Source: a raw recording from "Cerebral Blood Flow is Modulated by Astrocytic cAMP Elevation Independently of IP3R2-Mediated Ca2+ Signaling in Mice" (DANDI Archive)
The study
Astrocytes wrap the brain's blood vessels. The authors ask whether a rise in astrocyte cAMP changes vessel diameter, and whether that needs calcium release through the IP3 receptor type 2. bPAC, a bacterial enzyme that makes cAMP under blue light, was expressed in mouse cortical astrocytes by AAV.

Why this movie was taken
It is one of many recordings, from the control group compared with the bPAC mice; it was not chosen for its content and may be uneventful. An awake male C57BL/6j mouse, 10 weeks old, is filmed from above over somatosensory cortex with a one-photon macroscope. A red astrocyte calcium indicator brightens as calcium rises; vessels are dark and single cells are not resolved. Left: fluorescence, fixed contrast. Right: smoothed change from the first 14 s (mid-grey none, white +20%, black -20%). Blue light is on from 14.2 to 15.2 s; the even flash then is light leaking into the camera. The clip runs 0 to 89.4 s in 150 frames, 0.6 s apart, each averaging 3 raw frames; it is an excerpt of a longer recording. Blood volume, movement and bleaching also change brightness; motion and bleaching are uncorrected. Scale not recorded.

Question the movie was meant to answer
Does astrocyte calcium signal change around a blue-light pulse in a control mouse, and if so when and where?

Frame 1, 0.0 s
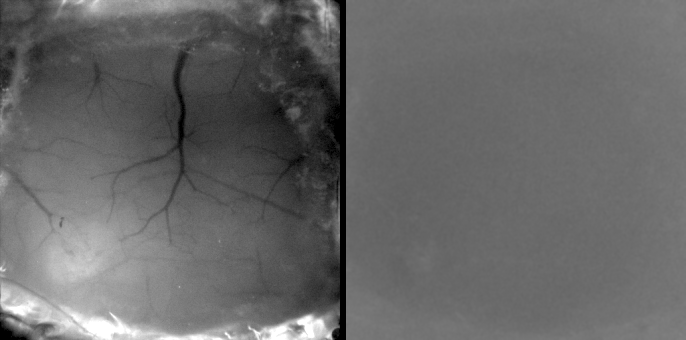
Cortical astrocytes tile the tissue and press their endfeet around arterioles, capillaries and venules, so they sit between neurons and blood supply. In awake mice, other work shows their calcium rising over seconds during arousal and locomotion, when noradrenaline acts on receptors that drive IP3 production and release calcium from the endoplasmic reticulum, largely through IP3 receptor type 2. cAMP is a separate messenger, and bPAC lets blue light raise it directly. This control mouse tests what the light pulse and the animal's own behaviour do without that bPAC-driven cAMP rise, assuming, as the control label implies, that it lacks working bPAC.

The astrocytes are unstimulated now, 14 s before the light. Pial vessels branch over the cortex as dark trees because haemoglobin absorbs light; the thick central trunk is probably a vein, though flow direction is not visible. Indicator fluorescence is strongest in a patch near one edge of the cortex, probably where more virus was expressed, so resting brightness does not map calcium level. The change map is nearly uniform and slightly darker than mid-grey, putting the signal a few percent below its 14 s average. That fits quiet astrocytes before a modest rise, but a blood-volume difference could contribute. No local calcium event stands out.

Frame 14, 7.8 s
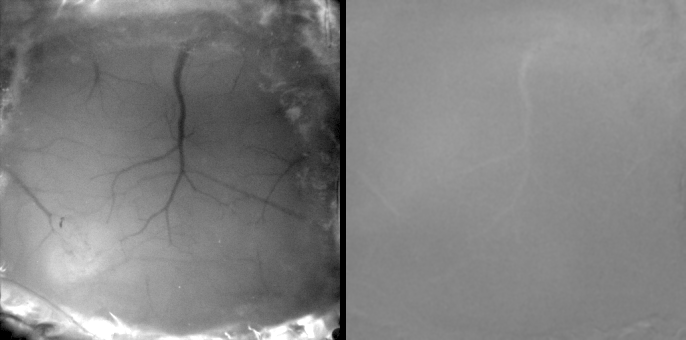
The astrocytes gave no distinguishable calcium event through 6.6 s; then the whole field climbs from about 3% below its average to about 2% above by 7.8 s, passing about 1% below at 7.2 s. This is over 6 s before the blue light, so the pulse cannot be the cause. A spontaneous arousal or movement could release noradrenaline and raise astrocyte calcium across the cortex at once, and the territory beside the central trunk rises slightly more than its surroundings.

Two features argue against reading this as calcium alone. The trunk and its branches gain proportionally most, about 1% more than the tissue beside them, and the large vessels lose contrast. Less blood in the veins would do this: in other work, locomotion onset briefly lowers haemoglobin in large draining veins before cortical blood volume rises (PMC11931294). Stray light, signal from the surrounding endfeet or a very small tissue shift could also contribute, but no narrowing is measurable. The rim outside the exposed cortex brightens too, although light scattered from the cortex could carry calcium signal there. The low earlier readings partly reflect an average that includes this brighter phase.

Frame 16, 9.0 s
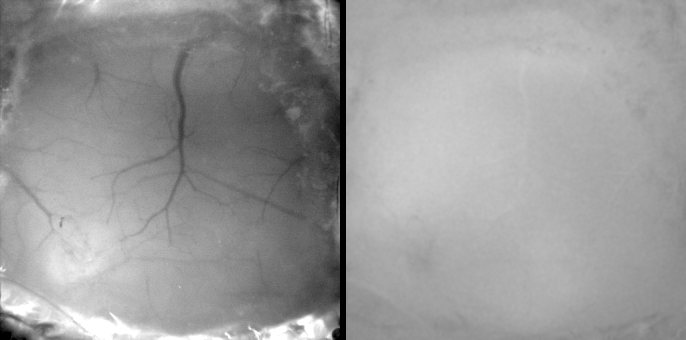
Astrocytes across the cortex are probably now raising their calcium together, still about 5 s before the blue light. The signal climbs steadily, about 3% per 0.6 s, from about 2% to 8% above its average, and the gain is largest in the broad territory beside the central trunk, now about 11% above. Within the window, the region of brightest resting fluorescence gains less, perhaps because its high baseline dilutes the proportional change.

The tissue between vessels is catching up with the trunk, whose earlier excess has about halved, and the outer rim gains less than the cortex. Evenly added stray light would have kept the vessels ahead, so this weakens the stray-light explanation, at least for this later phase. The early vessel-weighted phase may have been a separate movement or blood-volume effect. One vessel near the brightly expressing region even turns from relatively bright to slightly dark, as more blood or a small shift would produce.

Noradrenaline release during spontaneous arousal is a likely trigger, but the animal's behaviour is not visible here.

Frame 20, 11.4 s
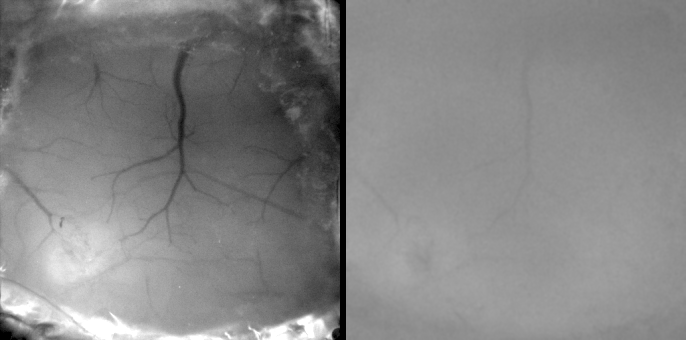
Whatever lifted the cortical signal has largely reversed before any blue light. The gain spreads across the trunk and evens out at about 10 to 12% through 10.2 s, then falls to roughly 3% within 1.2 s, with the territory beside the trunk, which gained most, also losing most.

Incoming blood probably explains part of this fall. Haemoglobin absorbs the indicator's light, and the trunk, its branches and a neighbouring vessel now stand out about 1% darker than the tissue, the reverse of their relative brightening at 7.8 s. Arousal or neural activity could bring in more blood on this timescale, although the trunk has not measurably widened. A small tissue shift or loss of stray light is also possible, since the outer rim dims too.

Astrocyte calcium rises in awake barrel cortex lasted about 14 s in other work (PMC10110578), so this drop looks too fast for calcium clearance alone. My 9.0 s reading of a shared calcium rise is therefore less secure.

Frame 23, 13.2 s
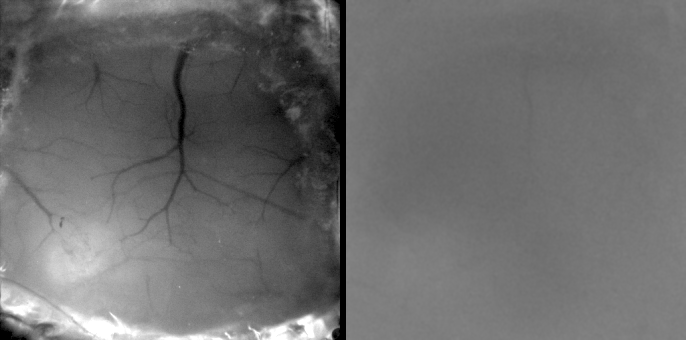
The cortical signal keeps falling, about 1 s before the blue light, and is nearing its starting level as whatever raised it wears off. It slides from about 3% above average to roughly 2% below in 1.8 s, more gradually than the previous drop. Because the average includes the bright phase, this is mostly a return to the early level, not clear evidence that calcium fell below rest.

The broad territory beside the trunk, which gained most in the rise, sinks to about 3% below, while the brightly expressing region stays nearer average. The vessels remain darker than the tissue, but by only about half as much as at 11.4 s, because the tissue between them is now dimming too. Blood filling the capillary bed after the surface vessels could do this, as could astrocyte calcium clearing; single-wavelength fluorescence cannot separate them. The outer rim dims as well, which scattered cortical light or a non-astrocytic change could each explain.

The light will therefore arrive on a falling baseline, and further dimming afterward would not by itself show a light effect.

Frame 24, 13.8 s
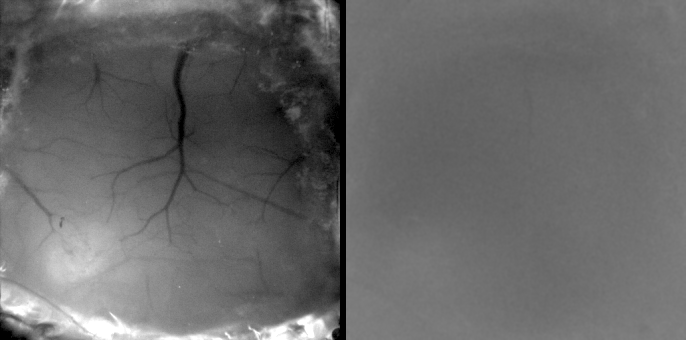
The cortical signal is still settling in the last moment before the blue light. It slips by about 1% in 0.6 s, slower than the 1.6 to 1.8% per frame just before, and reaches about 3% below average, its level at the start. The decline is slowing, but it is larger than the frame-to-frame variation of the quiet first seconds, so the cortex has not yet reached a steady baseline. No separate calcium event appears.

The brightly expressing region, which had stayed nearer average, now dims slightly more than the territory beside the trunk, and the trunk's leftover darkness fades further. That evening-out fits astrocyte calcium and blood volume both relaxing after the spontaneous episode, but one wavelength cannot show how much each contributes.

The astrocytes therefore probably meet the light soon after a spontaneous event rather than from long rest. Cerebellar astroglia have a refractory period after locomotion-driven calcium rises (PMC7710743); if cortical astrocytes do too, a weak response to the pulse would need cautious reading.

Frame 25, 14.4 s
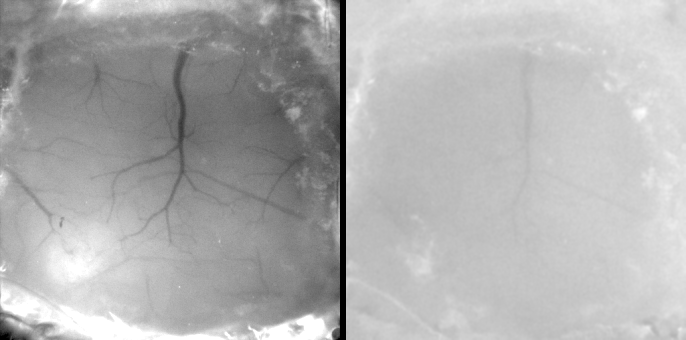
The blue light has reached the cortex, and this sudden brightening mainly reports that light rather than an astrocyte response. The signal jumps from about 3% below average to about 11% above in one 0.6 s frame, just after light onset and across the outer rim too. A global calcium rise through IP3 signalling would normally take longer, though a small one could be hidden beneath the flash.

The added signal bears the tissue's imprint: the trunk and a long side branch gain less than their surroundings, probably because haemoglobin absorbs blue light strongly, so this is not evidence of dilation. Patches of the outer rim gain most, perhaps by scattering more light or fluorescing under it. A small spot in the brightly expressing region gains slightly more than the tissue around it, though no more than the rest of the cortex. This corrects my earlier test: stray light returning through tissue need not favour vessels, so their pattern cannot exclude it.

Any calcium response must be judged after the light ends at 15.2 s.

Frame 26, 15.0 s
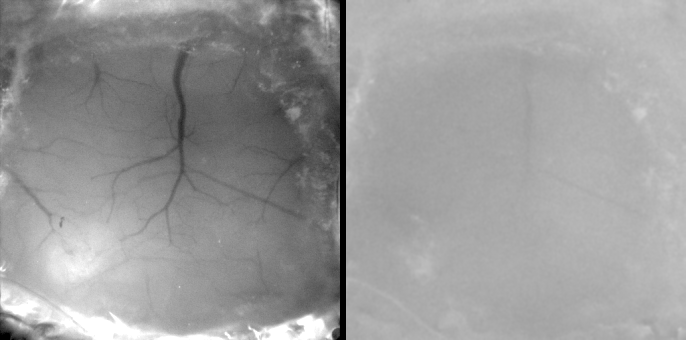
The astrocytes still show no separable calcium response, because blue light dominates the signal and that contribution is now shrinking. The whole field falls from a little over 10% above average to roughly 7%, in cortex and outer rim alike. This frame probably averages raw frames from both sides of the light's end at 15.2 s, so a partial flash would explain the drop without any calcium being cleared.

The flash's imprint weakens in place: the bright rim patch and the spot in the brightly expressing region dim where they were, as a scaled-down light pattern should, and no wave or new focus appears in the astrocyte territory. The trunk and its lower branches lose much of their relative darkness, but the long side branch keeps more of its own. Slightly more blood in that branch, or a small tissue shift, could explain this; no widening is visible.

A small calcium change could still be hidden under the remaining light.

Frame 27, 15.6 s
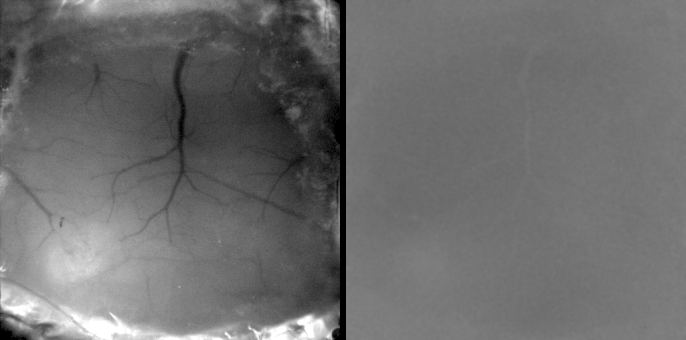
The astrocytes come out of the pulse with no clear immediate calcium response. With the light off, the signal falls from roughly 7% above average to about 2% below, about 1% higher than just before the pulse. So large a fall in one 0.6 s frame, shared by the outer rim, marks the end of the flash rather than calcium being cleared. A slower response could still develop, since IP3-driven calcium release often takes seconds.

The leftover 1% is largest in the trunk, its lower branches and the vessel near the brightly expressing region, which are now faintly brighter than the tissue. Slightly less blood there, or a small movement when the light came on, fits that pattern better than astrocyte calcium, but no narrowing is measurable and a small calcium rise is not excluded.

The rim patch and the small spot in the brightly expressing region lose their excess with the light, so they were responding to the light itself. The long side branch also loses most of its darkness, so my suggestion at 15.0 s that it held more blood now looks less likely; light absorption explains it better.

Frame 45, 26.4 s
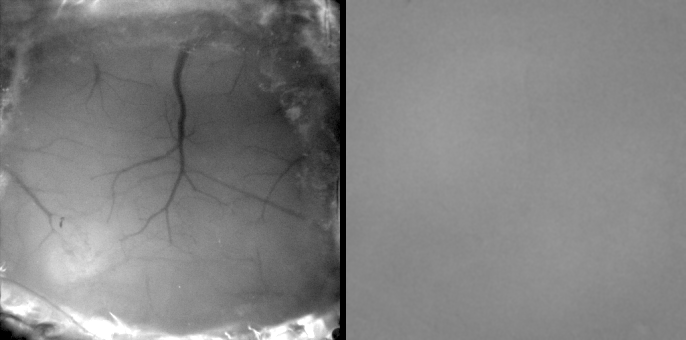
The astrocytes probably begin a second shared calcium rise, but only about 7 to 8 s after the light ended. First the cortical signal sinks further, from about 2% below average to a broad trough near 5% below from 18 to 22 s. It then climbs in two stages: to about 1% below by 24 to 25 s, and to roughly 2 to 3% above average by 26.4 s.

The outer rim dips less than the cortex, so the trough is partly cortical. More blood absorbing light or calcium falling could each cause it; bleaching alone would not recover.

The trunk brightens slightly ahead of the tissue as the first stage starts, and parts of the rim gain nearly as much as the cortex, so less venous blood or a small movement probably opens the episode. The later stage is mainly cortical and largest in the territory beside the trunk, with tissue around the brightly expressing region following about 1 s later. That stage suits calcium better, though falling blood volume could contribute. A similar episode preceded the light, so spontaneous arousal is likelier than a delayed light response, but one pulse cannot settle it.

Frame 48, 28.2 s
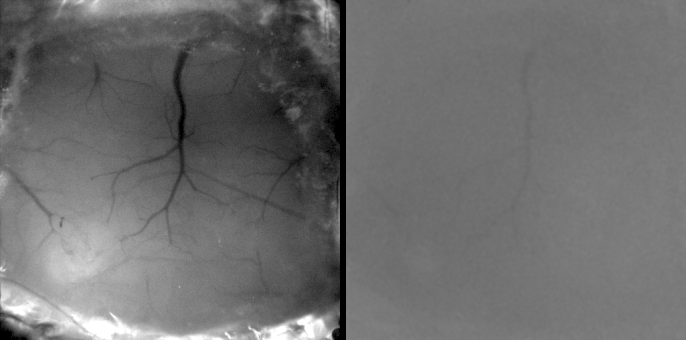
The second shared rise has peaked and is reversing, probably because more blood now absorbs the indicator's light rather than because astrocytes are clearing calcium alone. The signal holds near 2 to 3% above average through 27.0 s, then falls to about 2% below by 28.2 s, with the territory beside the trunk, which gained most, also losing most.

The trunk is faintly darker than the tissue by 27.0 s, before the main fall. Its lower branches and the neighbouring vessel follow, as they did at 11.4 s. Repetition of the same sequence suggests a recurring brain-state or movement episode with a delayed vascular phase, although no widening is measurable. Loss of stray light or slight tissue movement could also darken vessels, and the outer rim dims too.

So quick a fall weakens my 26.4 s preference for calcium: the rise may have been partly falling blood volume. Because a similar cycle preceded the pulse, this one still gives no clear light effect.

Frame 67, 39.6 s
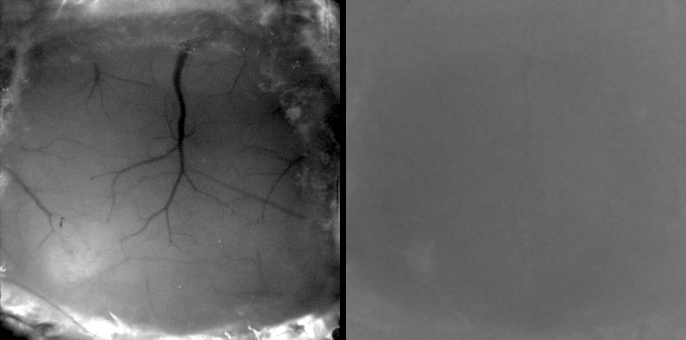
The astrocytes settle into a second quiet trough, with no sustained delayed calcium response emerging up to about 24 s after the light. The cortical signal finishes its fall, from about 2% below average to about 5% below by 30.6 s, and stays near there. Two brief brightenings of about 2% interrupt it, near 36 s and 39 s, each over within about 2 s. They are nearly equal across the cortex, including the brightly expressing region, and the outer rim shares most of them. The trunk turns slightly brighter than the tissue during each and slightly darker as each ends, a faint copy of the larger episodes, so small movements or blood-volume changes explain them better than a local calcium event.

The trunk and its branches lose most of their relative darkness by about 31 s, while the tissue between them keeps dimming. My 28.2 s emphasis on blood therefore needs narrowing: blood in the large vessels cannot alone explain the trough. Blood in the capillary bed, calcium clearance and some bleaching remain possible.

The small spot in the brightly expressing region stands out only because it dims less, as does the outer rim. Background fluorescence or scatter may dilute its changes; it is not a new calcium focus.

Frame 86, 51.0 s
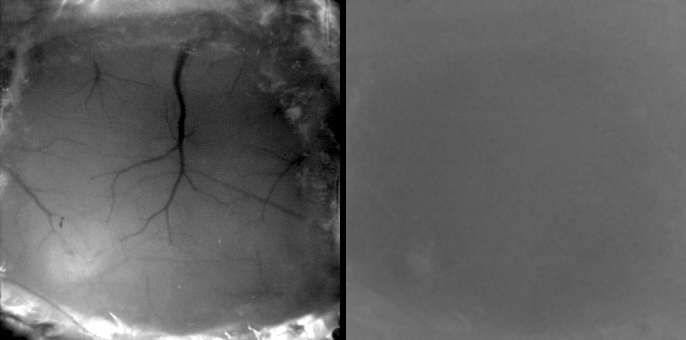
The astrocytes stay quiet, with no sustained calcium event up to about 36 s after the light. The cortical signal remains roughly 5 to 6% below average apart from one brightening of about 2% that builds from 43.8 s, peaks at 45.0 s and is gone by 46.8 s. It is graded over several frames, so it is a real small event and not flicker. It is nearly equal across the cortex, most of it reaches the outer rim, and the trunk turns slightly darker than the tissue as it ends. That again fits a small movement or a blood-volume change, and it is brief for a population calcium rise.

The previous trough turned into a large rise within a few seconds, but this one has lasted about 20 s. That weakens any idea of a regular cycle: the two large rises look more like irregular, separate episodes, as spontaneous arousal or movement would produce. The small brightenings may be weaker versions of them.

By 51.0 s the vessel beside the brightly expressing region is very faintly brighter than its tissue. Slightly less blood or a small tissue shift could do this; no narrowing is visible. The small spot persists without spreading, so it still shows no local calcium response.

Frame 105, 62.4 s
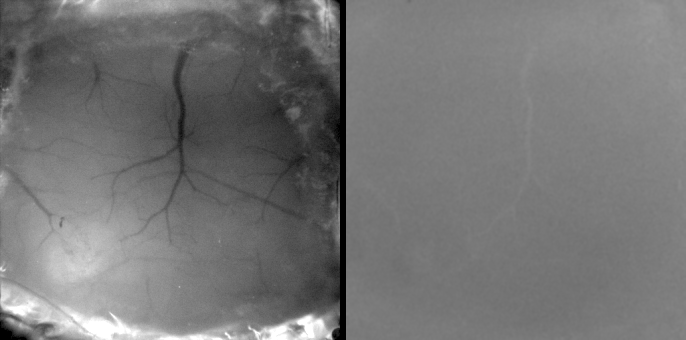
The cortex enters a third shared brightening, again most likely from the animal's own arousal or movement, since it starts about 45 s after the light ended. The astrocytes had stayed quiet until then: the signal sat near 5% below average, apart from two brief, cortex-wide brightenings of about 2%, near 52.8 s and 58 s, like those seen earlier in this trough. Between 60.6 and 62.4 s it climbs about 5% to near average, most strongly in the territory beside the trunk.

The whole field is displaced very slightly sideways at 62.4 s, in the same direction throughout, which fits a movement of the animal. The trunk and its lower branches also brighten more than the tissue, as at 7.8 s. Less blood in these veins would do this, and a tissue shift or added stray light could contribute; no clear narrowing is visible. The outer rim brightens about as much as the cortex, so this opening phase is probably not calcium alone. Its return makes a one-off disturbance a less likely explanation for 7.8 s.

The small spot no longer stands out because the surrounding tissue has caught up, further evidence against a local calcium focus.

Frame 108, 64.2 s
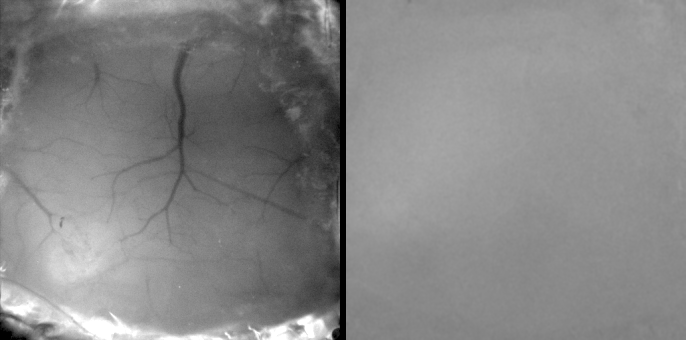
The astrocytes are probably now adding a shared calcium rise to the faster change that opened this third episode, about 49 s after the light ended. The trunk's relative brightening disappears by 63.0 s while the overall signal barely changes. The slight sideways displacement of the cortex is still present at 63.0 s, so a brief loss of blood explains that vessel brightening better than the tissue shift does. Tissue between the vessels then climbs from near average to roughly 3% above by 64.2 s, about 5% in the territory beside the trunk, with less gain around the brightly expressing region.

This repeats the order at 7.8 to 9.0 s: vessels first, then broad tissue. The repeat supports two processes, perhaps a movement or vascular effect followed by noradrenaline-driven calcium release. The territory beside the trunk gains most but does not rise earlier than its neighbours, so it probably responds, expresses or is perfused differently rather than starting the event. The outer rim brightens too, and most of the gain comes within about 1 s, so calcium is unlikely to explain all of it. Nothing ties the episode to the pulse.

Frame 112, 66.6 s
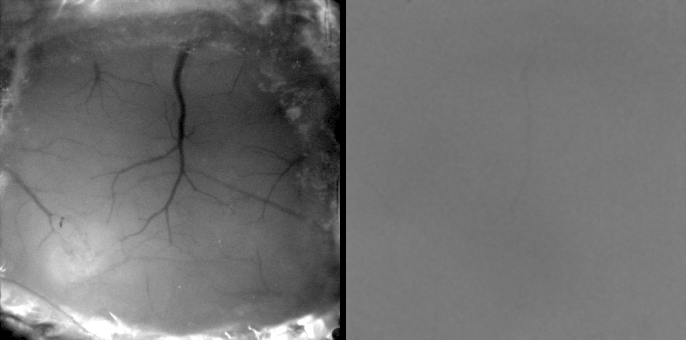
The third shared episode is already collapsing, and more blood absorbing the indicator's light probably drives part of the fall, alongside any calcium the astrocytes are clearing. The cortical signal holds near 3% above average through 64.8 s, then drops steadily to about 2% below by 66.6 s. The territory beside the trunk, which gained most in the rise, loses most and ends slightly darker than its surroundings.

The trunk, its lower branches and the vessel near the brightly expressing region turn darker than the tissue by 65.4 s, as the fall begins, then fade into it while the tissue keeps dimming. Surface vessels filling before the capillary bed could give this order, though no widening is measurable, and slight tissue movement remains possible.

All three large episodes have now ended this way, one of them before the light, so the pattern probably belongs to the awake brain rather than the pulse. The plateau was brief and the outer rim dims too, so my 64.2 s reading of an added calcium rise is less secure.

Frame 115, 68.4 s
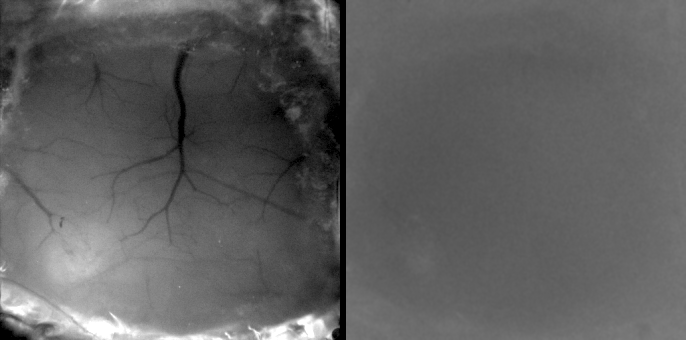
The cortex completes the third episode by dropping into another trough, probably as blood filling the capillary bed absorbs more light while any raised astrocyte calcium clears. The signal falls steadily from about 2% below average to roughly 6% below by 68.4 s. That is near or slightly under the 4 to 6% floor before this episode, so most of it is a return to the quiet level. Bleaching is far too slow to cause the drop.

The trunk's remaining darkness fades into the surrounding tissue, so blood in large surface vessels cannot explain the continued fall. The outer rim dims less, making the edge of the exposed cortex visible, which places much of the loss in the brain tissue itself. Calcium and capillary blood remain inseparable at one wavelength.

The small spot in the brightly expressing region reappears because it dims less, as in earlier troughs, so it is still not a calcium focus. Low phases have now followed all three episodes, which suggests a shared aftermath even though their timing is irregular.

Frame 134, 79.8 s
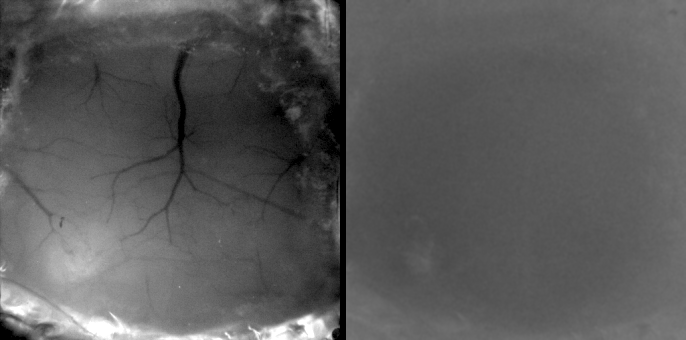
The astrocytes stay in the third trough, with no sustained calcium event up to about 65 s after the light. The cortical signal settles near 6% below average from 69 s. One small event interrupts it: a brightening of about 2%, nearly equal across the cortex and shared by the rim, peaks at 73.2 s, and the signal then dips to about 7% below at 75 to 75.6 s before settling again.

The vessels follow the same order as in the large episodes. The trunk and its branches turn faintly brighter than the tissue at 72.6 to 73.2 s, then darker at 74.4 s, and recover by 76.2 s. Blood leaving and then refilling these vessels would explain that order, and the cortex is not clearly displaced, so a tissue shift is less likely. Any calcium contribution is too small to separate.

The quiet floor is about 1% lower than before the third episode. Accumulated bleaching of the indicator could explain that, as could capillary blood or lower resting calcium.

The small spot in the brightly expressing region keeps a fixed, irregular outline and neither spreads nor pulses. That again favours signal diluted by calcium-insensitive fluorescence or scatter over local astrocyte activity.

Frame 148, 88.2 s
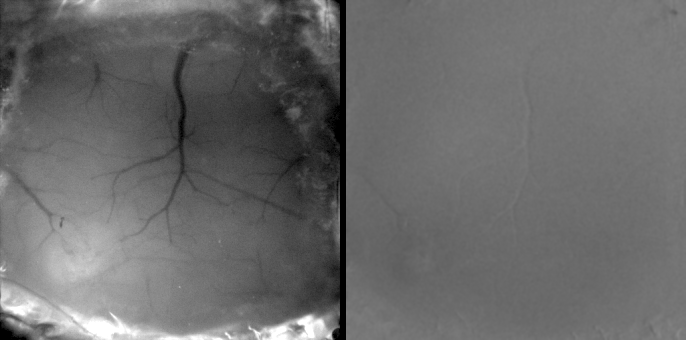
The cortex starts a fourth shared brightening, about 72 s after the light ended, and the animal has probably just moved. The astrocytes stayed quiet through 86 s, with the signal 5 to 7% below average. It then climbs to about 4% below by 87.0 s and 3% below by 88.2 s.

By 88.2 s the trunk and its lower branches carry a thin bright edge with a faint dark edge alongside. The whole field is displaced slightly sideways from 87.6 s, the largest displacement so far, which produces such paired edges, whereas narrowing alone should brighten both sides. A tissue shift therefore contributes to the vessel changes here, and a smaller one accompanied the third episode, without excluding blood volume.

Movement would fit arousal and noradrenaline-driven calcium release. The territory beside the trunk again gains most and the brightly expressing region less, so a shared calcium rise may be starting, although falling blood volume could contribute and the rim brightens slightly. Another episode this late further weakens any link to the pulse.

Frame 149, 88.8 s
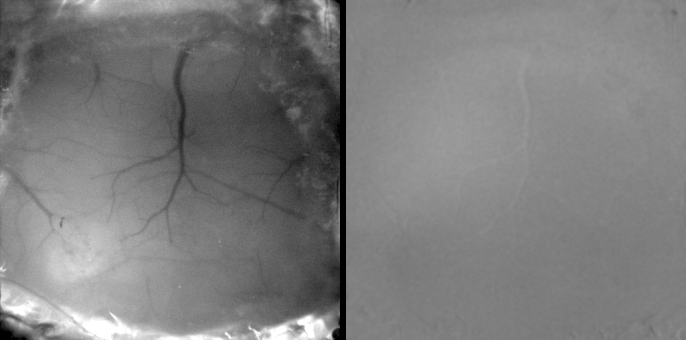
The fourth shared episode accelerates across the cortex, probably with astrocyte calcium rising on top of a faster movement or blood-volume effect. The signal goes from about 2% below average to 1 to 3% above in 0.6 s. The territory beside the trunk gains most, while the brightly expressing region lags. This is the same regional order as before, but so quick a step, shared by the outer rim, is unlikely to be calcium alone.

The trunk and its side branch are now faintly brighter as fuller bands, and the dark edge that accompanied them at 88.2 s has weakened. A sideways shift alone should keep the paired edges, so less blood in these vessels or added stray light probably contributes. That narrows my 88.2 s emphasis on tissue shift; no narrowing can be measured.

The clip ends before this episode can peak. Four irregular episodes, one before the pulse, suggest spontaneous brain state or movement, with no detectable light-locked calcium response, although a small one could be hidden.

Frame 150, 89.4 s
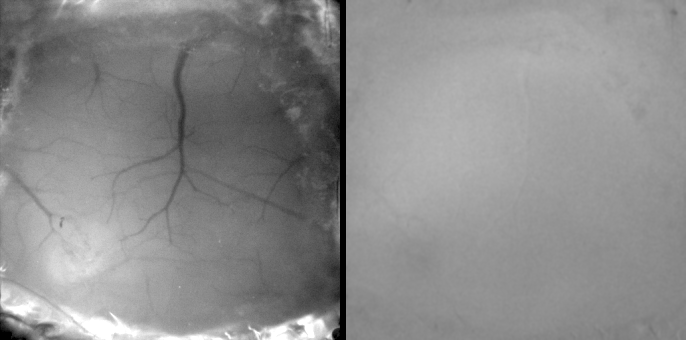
The cortical tissue is now catching up with the vessels as the fourth shared episode keeps rising, and astrocyte calcium probably contributes. The signal climbs from about 1 to 3% above average to roughly 5 to 6% in 0.6 s. The territory beside the trunk is still ahead and the brightly expressing region still lags.

The trunk and side branch lose most of their relative brightening, leaving faint thin edges that fit a small residual tissue shift. Vessels first, then broad tissue, is the order seen at 7.8 to 9.0 s and 62.4 to 64.2 s. Whatever lifted the vessels at 88.8 s was therefore brief, and evenly added stray light explains the continuing rise poorly. The outer rim brightens too, and so fast a gain is unlikely to be calcium alone.

The clip ends mid-rise, about 74 s after the light. The shared episodes in this control mouse look spontaneous, with no detectable light-locked astrocyte response, though one pulse cannot exclude a small one.

